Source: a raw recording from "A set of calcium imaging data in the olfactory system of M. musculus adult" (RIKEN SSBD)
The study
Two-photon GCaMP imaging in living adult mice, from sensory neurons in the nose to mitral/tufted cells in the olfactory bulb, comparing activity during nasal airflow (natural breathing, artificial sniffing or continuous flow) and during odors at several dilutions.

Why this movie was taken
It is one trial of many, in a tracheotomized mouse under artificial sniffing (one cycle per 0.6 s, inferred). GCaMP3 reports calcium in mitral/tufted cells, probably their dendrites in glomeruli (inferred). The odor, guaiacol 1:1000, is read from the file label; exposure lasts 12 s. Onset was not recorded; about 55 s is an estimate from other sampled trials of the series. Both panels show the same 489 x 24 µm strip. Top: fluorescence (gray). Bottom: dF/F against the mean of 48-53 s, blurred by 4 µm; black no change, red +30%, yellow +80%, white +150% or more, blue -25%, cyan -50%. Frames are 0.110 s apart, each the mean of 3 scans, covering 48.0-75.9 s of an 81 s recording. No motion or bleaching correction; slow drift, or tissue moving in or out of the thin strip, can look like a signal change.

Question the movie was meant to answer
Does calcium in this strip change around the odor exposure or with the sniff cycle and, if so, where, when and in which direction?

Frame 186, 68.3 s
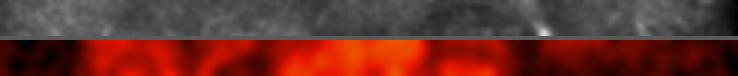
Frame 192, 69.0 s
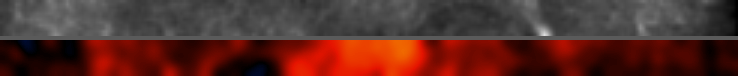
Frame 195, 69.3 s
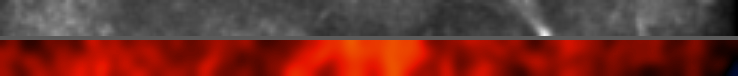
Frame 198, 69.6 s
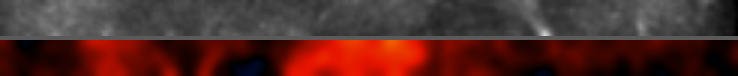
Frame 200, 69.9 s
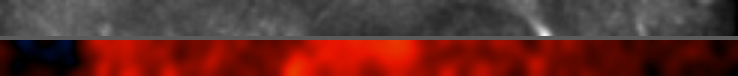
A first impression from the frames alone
One glomerulus-sized unit rebounds and bursts irregularly for about 8 s after the guaiacol response ends. Seen: as its neighbours collapse, the middle rises again to about +43% by 68.1-68.2 s. It then peaks near +36% (71.6 s), +46% (72.6 s) and +34% (73.9 s), and is rising again at 75.9 s. The patch is about 70 µm across, stops sharply at the rounded patch and brightens in the raw image at 72.6 s. Single air pulses do not explain intervals of 1.0-1.3 s. Known: mitral cells sharing a glomerulus can synchronize slow depolarizations through dendritic glutamate in slices. Inference: release from lateral inhibition, self-excitation or lingering odor at a high-affinity receptor. Earlier notes report similar after-responses in three other trials, which argues against drift.

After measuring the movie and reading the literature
One glomerulus stays active after the odor ends
In one mouse smelling guaiacol, a patch of olfactory bulb about 70 micrometres wide stayed bright and flickered irregularly for about 8 seconds, to the end of the clip, after its neighbours had mostly quietened, in 4 of 4 trials, but the flicker began before the odor response ended and so is not simply a rebound.

The cause of this signal was not tested: the available movies hold no odor trace, sensory-terminal imaging, blank or second odor. What follows is about one patch in one field, in four trials of guaiacol 1:1000.

During odor most of the strip brightens and pulses with the artificial sniff (1.66 Hz). When the odor ends near 67.8 s the strong responders fall towards baseline. One dim region between them does not: in 4 of 4 trials it stays at +38 to +67% until the clip ends, while in the main movie its neighbours are at +14% and +25%. Slow events ride on it. The same detector finds 11 after offset over four trials, against 1 in the far-left unit and 0 in three other regions; 10 of the 11 are confined to the patch. The patch is about 70 um wide with a right border fixed at 283-284 um, and its halves move together (r=0.98). That it is one glomerulus is inferred from size and unity.

The reader's account needs two corrections. First, the bursting does not start when the response ends: 10 events occur during odor and 1 before it. Second, the abrupt rise at 68.1 s is prominent in 1 of 4 trials, and the mean signal falls across offset in 4 of 4. In odor, the patch opposes its neighbours in only one trial (r -0.42; others +0.18 to +0.63). Release from lateral inhibition is therefore unlikely.

Could the data handling have made it? Averaging three scans and a fixed baseline cannot confine events to one patch with a fixed border. The wide left border is partly an adjacent strip decaying. The thin strip leaves axial motion incompletely checked: image match explains 7-34% of the fluctuation, most remains, and known neighbours do not change with it. Absolute percentages depend on the display's black level.

What remains is a response weakly locked to sniffs even in odor (0.08-0.11 of mean against 0.26) and slow to switch off. Guaiacol lingering at a sensitive receptor and persistent mitral/tufted excitation are both open; imaging sensory terminals would help to decide. Burst times look alike across trials on some tests, not others: a lead only.

The nearest paper opened shows mitral and interneuron signals outlasting light activation of one glomerulus; prolonged mitral responses after one inhalation and glomerulus-specific ongoing fluctuations are also known. New here is the multi-second, patch-wide odor tail with shared slow events. An odor-afterimage paper that may contain it could not be opened, and the dataset's paper was not found. I judge this a new case of a known kind.

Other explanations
1. Lingering odor at a sensitive receptor keeps the level raised (about 45%; compatible with the best explanation). For: plateau while neighbours fall; weak sniff locking, as near-saturated input would give. Against it for the bursts: rises show no consistent sniff phase (R 0.06, 0.16, 0.65, 0.56; 5-6 rises per trial, weak test). Decisive test (terminals or odor trace) cannot be run.
2. Persistent M/T depolarisation or self-excitation (about 40%; compatible). For: patch-wide, slow, irregular events, present before offset. Untested.
3. Release from lateral inhibition at offset (about 10%). For: the steep rise in 1 of 4 trials. Against: mean falls at offset in 4 of 4; 10 events occur in odor; slow signal against neighbours in odor has r 0.18, 0.31, -0.42, +0.63, so only trial 14 fits inhibition.
4. Drift, axial motion or splice artefact as the main cause (about 3%). Against: fixed right border, lateral r -0.14 to 0.05, no repeated frames, image match explains 7-34%.
5. Scattered neighbour light as cause of the tail (under 5%). Against: neighbours at 2-25% do not share the events. The patch at 292-340 um follows weakly (slope 0.13), probably spill from the middle.
6. Ongoing fluctuation unrelated to odor (about 10%). For: small baseline events. Against: slow SD 2.9-4.2% before, 6.6-12.6% after; 1 against 11 events.

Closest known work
Nearest opened: PMC6175855, passages: in one light-activated glomerulus the neuropil signal ends within about 0.5 s, while many interneuron and a few mitral signals outlast the light. Same: single glomerulus, output outlasting stimulation. Left as new here: an odor-driven, patch-wide M/T signal lasting at least 8 s with slow shared events in 4 of 4 trials.
- PMC6597857, opened at passages: some mitral responses outlast sensory input after one inhalation; disinhibition judged unlikely, intrinsic bursts or external tufted drive proposed. Differs: single inhalations.
- PMC13116878, opened at passages: glomerulus-specific basal activity with ongoing fluctuations and functional unity in awake mice. Differs: no post-odor tail in passages read.
- PMC4219419, opened at passages: 15 s odors, mitral cells with slow rise/decay and occasional off-responses. Differs: single cells.
- PMC3578271, opened at passages: off-responses in juxtaglomerular cells; no spontaneous neuropil transients apart from deep breaths.
- PMC4254087, opened at passages: mitral bursts over 100 s, asynchronous between neighbours.
- PMC3610170, opened at passages: offset responses can follow sniff bursts; here sniffing was artificial.
- PMC3761593 (Patterson et al. 2013, 'persist as an odor afterimage'): not opened, not in the open collection; title from a reference list. By title the nearest of all; it may already contain this.

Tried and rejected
- Release-from-inhibition rebound: not supported as a general account.
- Lateral motion and neighbour scatter: rejected as main causes. Axial motion: limited, not excluded.
- Sniff-gated bursts: phases inconsistent, too few events.
- Strict trial-to-trial timing: not established.
- The high between-trial baseline correlation in a check (r 0.83-0.89) is probably a filter artefact, the onset step leaking into the wide high-pass; discarded. The same filter could disturb counts close to onset and offset, so windows start 1.6 s after onset and 0.7 s after half-offset.
- The window-restricted redo in a check was cut off in the output and is not used.
- A check returned no output; redone in a check.
- Colour-panel percentages were not decoded.

